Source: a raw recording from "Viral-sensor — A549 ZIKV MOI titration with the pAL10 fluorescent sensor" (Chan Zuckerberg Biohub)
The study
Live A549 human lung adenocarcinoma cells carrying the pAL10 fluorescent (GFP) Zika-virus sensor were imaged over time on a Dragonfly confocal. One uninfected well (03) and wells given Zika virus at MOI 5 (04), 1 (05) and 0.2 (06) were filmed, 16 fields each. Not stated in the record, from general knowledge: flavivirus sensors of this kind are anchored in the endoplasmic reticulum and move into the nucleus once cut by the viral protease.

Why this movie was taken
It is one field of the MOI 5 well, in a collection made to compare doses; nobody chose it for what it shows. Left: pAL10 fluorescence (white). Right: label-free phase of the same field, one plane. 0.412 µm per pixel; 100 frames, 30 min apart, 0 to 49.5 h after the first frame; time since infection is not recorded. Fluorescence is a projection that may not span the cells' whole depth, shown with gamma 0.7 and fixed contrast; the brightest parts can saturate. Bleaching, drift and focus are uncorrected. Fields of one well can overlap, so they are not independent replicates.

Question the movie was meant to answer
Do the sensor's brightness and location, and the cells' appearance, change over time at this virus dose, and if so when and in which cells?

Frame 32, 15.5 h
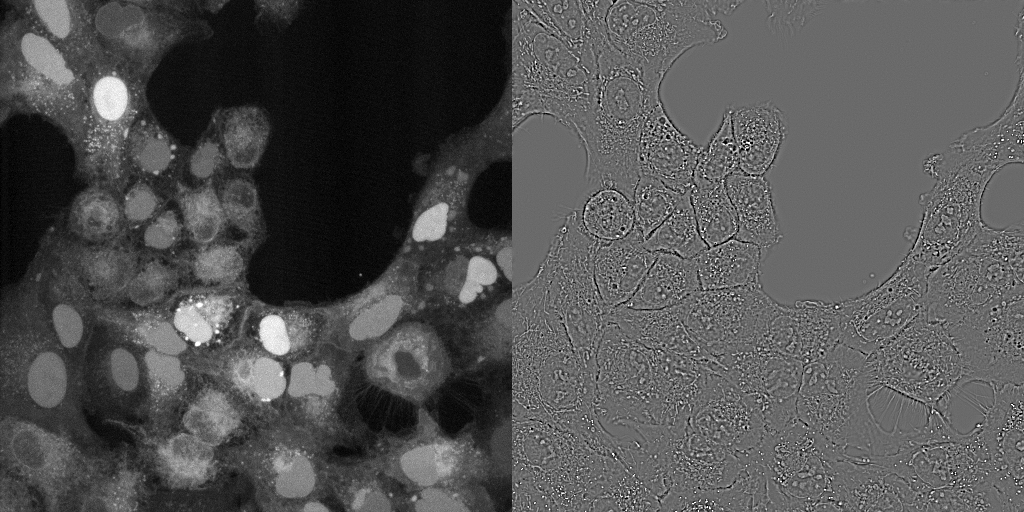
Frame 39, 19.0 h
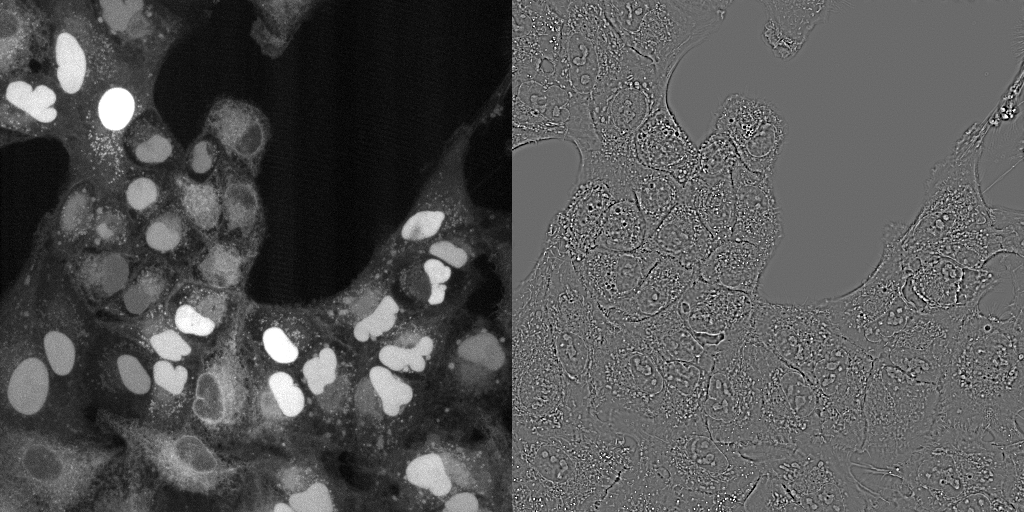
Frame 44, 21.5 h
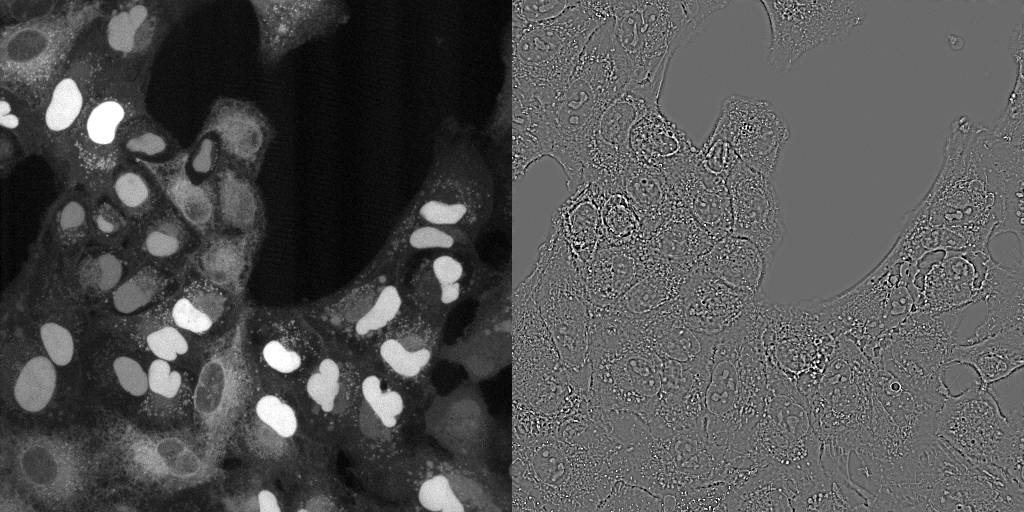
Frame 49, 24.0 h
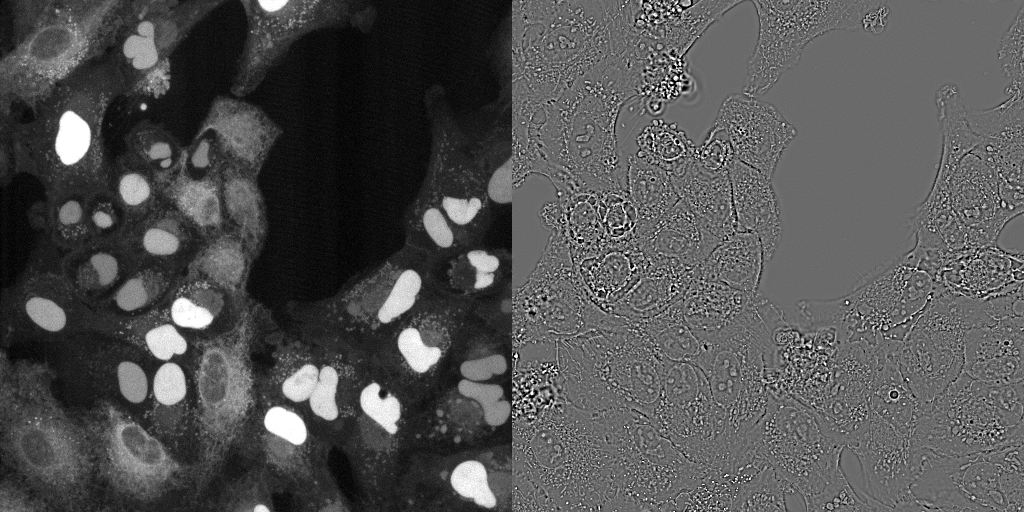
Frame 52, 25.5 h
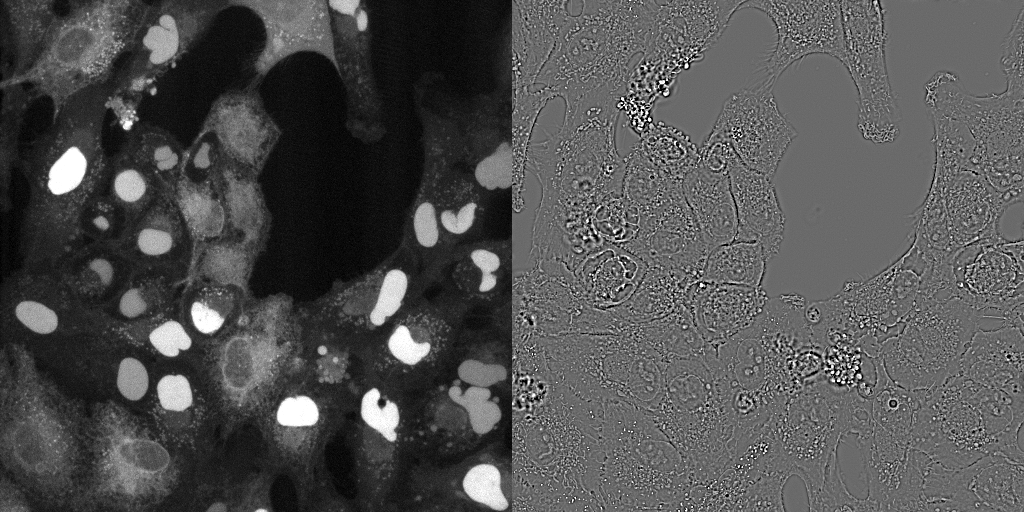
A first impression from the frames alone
Both daughters of one division seem to escape sensor cleavage while filled cells surround them, and one rounds up about 35 h later. Frames: an ER-pattern cell is rounded at 14 h among retraction fibres, and two small cells replace it by 15.5 h. They appear to become the rimmed lower-sheet pair. One daughter can be followed with a dim, rimmed and often lobed nucleus from about 18 h to 49 h, touching filled cells and debris, then contracts at 49.5 h. Inference: the holdout state may be inherited, through a shared interferon state, low receptor or sensor processing, escape from infection, or being near mitosis when viral translation was starting. The other traceable sister pairs here (edge sisters at 8-11 h, bright sisters at 12-14 h) also behave alike, so cleavage timing may follow lineage more than chance infection. The persistent ER pattern is well supported; the lineage link across sampled frames is moderately supported.

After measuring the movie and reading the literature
Two sister cells stay unlit among infected neighbours
In a dish of lung cells given Zika virus, one cell divided at about 14 hours and neither daughter switched on the infection sensor over the next 35 hours, most likely because their mother had not been productively infected before it divided.

First, what cannot be tested. Whether a resistant state is inherited needs sisters born before virus was added, or a stain for viral protein. Neither is available, so the cause stays inferred.

Biology seen. Most cells move the Zika sensor into the nucleus in one wave: 2 detected filled nuclei at 12 h, 17 at 15 h, 27 at 18 h, 30 at 21 h, then a plateau. One cell just below the island did not. It rounded at 14.0 h and was two cells by 14.5 h. Both daughters re-formed dim, rimmed, often lobed nuclei, and both could be followed to the last frame (2 of 2). At the usable points their nucleus/cytoplasm ratio was 0.41-0.84 until the upper one reached 1.06 at f99; two misplaced discs on B are excluded. In the last frame the upper daughter rounded with a dark chromosome-like patch, probably mitosis 35 h after birth, but this is one frame.

Sister agreement. At 22 h, in four MOI 5 fields, 18 of 18 hand-traced pairs agreed: 13 filled and 5 unfilled. Unrelated cells at matched distance agreed about 0.53 of the time, and 0.14 around the unfilled pairs. Without two pairs whose mother was already filled it is 16 of 16 against 0.51. So filled/unfilled fate follows lineage beyond proximity in these pairs, with the caveat that scoring was not blind. Fill time was not tested; by eye unrelated neighbours fill in the same few frames.

How lasting. Of the 5 unfilled pairs, 2 stayed unfilled to f95-100, 1 filled in both daughters at about 30-34 h, and 2 were not followed to the end. The state is therefore not always final.

Interpretation. The ordinary reading suffices: a mother without productive infection passes none to either daughter, and an infected mother passes it to both. Missed cells are common, 51 of 168 (30%) at 22 h, despite nominal MOI 5. Mitosis as such did not block cleavage: two neighbouring mothers dividing within 1.5 h gave filled pairs. The 35 h escape may reflect interferon, which A549 cells make and which restricts Zika, but that is untested.

Literature. The record reports no result. The nearest opened paper, PMC6299096, shows sister agreement beyond proximity under cisplatin. What is left as new is a small, expected case for a Zika sensor. Next test: sisters born before infection against equally close unrelated cells, with interferon signalling blocked in one arm.

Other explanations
1. Heritable cell-intrinsic resistance set before exposure, about 12% as main cause. For: 18 of 18 sister agreement beyond proximity; 35 h unfilled beside filled cells. Against: predicts the same as an uninfected mother for divisions after inoculation; 1 of 5 unfilled pairs (002000) later filled in both daughters, so that pair was not refractory.

2. Paracrine interferon protecting cells missed in the first round; a probable contributor to persistence (about 50%, compatible with the main reading). For: plateau in all four MOI 5 fields; unfilled non-sister C, left of B, also lasts to the end. Against: no direct evidence; slow secondary infection or loss of inoculum would also plateau; an isolated 002000 cell filled late at about f53-55.

3. Sensor uncleavable in this lineage, about 5%. Ordinary brightness and ER pattern argue weakly against; not excluded.

4. Being near mitosis when translation began, about 3%. Against: two neighbouring mothers dividing within 1.5 h of this one (f26-28) each gave two filled daughters (2 of 2), as did a 001001 mother dividing at f32.

5. Local neighbourhood effect, about 3%. Against: distance-matched unrelated cells around the five unfilled pairs agree only 0.14, and 0.0 around A and B. For: unfilled cells do cluster in 003003 (10 of 13 have an unfilled nearest neighbour).

6. Mis-tracking of the reported division, under 2%; excluded by full-rate frames.

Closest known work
Nearest opened: PMC6299096 (passages). Sister colon-cancer cells share division and cisplatin-death times (rho about 0.73 and 0.64), and unrelated cells at similar distance do not. Same: sister agreement beyond proximity under a challenge. Differs: drug, not virus; far larger and quantitative. Left as new: 18 hand-traced pairs showing the same for Zika-sensor filling, with an ordinary explanation.
- PMC9640912 (opened in passages): ER-anchored, NLS-bearing flavivirus protease reporter filmed in DENV-infected U2OS. Same reporter logic; no sister analysis in the passages read.
- PMC7290589 (opened in passages): interferon restricts Zika over 100-fold in A549; population assay.
- PMC7349056 (opened in passages): Zika-infected A549 make interferon through RIG-I; population assay.
- PMC6039982 (abstract only): lineage correlations in A549 under a toxin.
- PMC13307960 (abstract only): heritable innate-immune expression states in macrophage clones.
No report of sister agreement in flavivirus sensor cleavage was found in ten searches, which is limited evidence of absence.

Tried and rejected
- Could not be run: sisters born before virus was added; viral protein or interferon staining.
- Not run: sister-versus-neighbour fill TIMES. By eye, unrelated cells in the crop fill within the same few frames as sisters, so the first reader's 'cleavage timing follows lineage' is not shown. Only fate at f45 was tested.
- Limits of a check: scored by hand by me, not blind, only pairs I could trace; three pairs are moderate traces (main island f16-17, main f21, 001001 f32). Matched cells reuse the same field, and one pair had no matched cells. The product it prints rounds to zero and is not used as a p value.
- Against the reading: the 002000 pair filled late; B's ratio at f50 and f70 exceeded 1 (misplaced disc); the mother read 1.12 at f25, in a crowded patch.
- Detector misses merged nuclei and gives 0-4 false hits in the uninfected movie.
- Projection and display: a partial-depth projection can blur overlapping island cells and hide out-of-plane signal, and saturation clips filled nuclei. It could mis-score single island cells (including one of the 5 unfilled pairs), but not plausibly make a dark, rimmed nucleus in A and B for most of 70 frames beside saturated ones. No splicing or averaging was seen; all 100 frames were available.
- Death or collapse for A's last-frame rounding was set aside, on one frame.

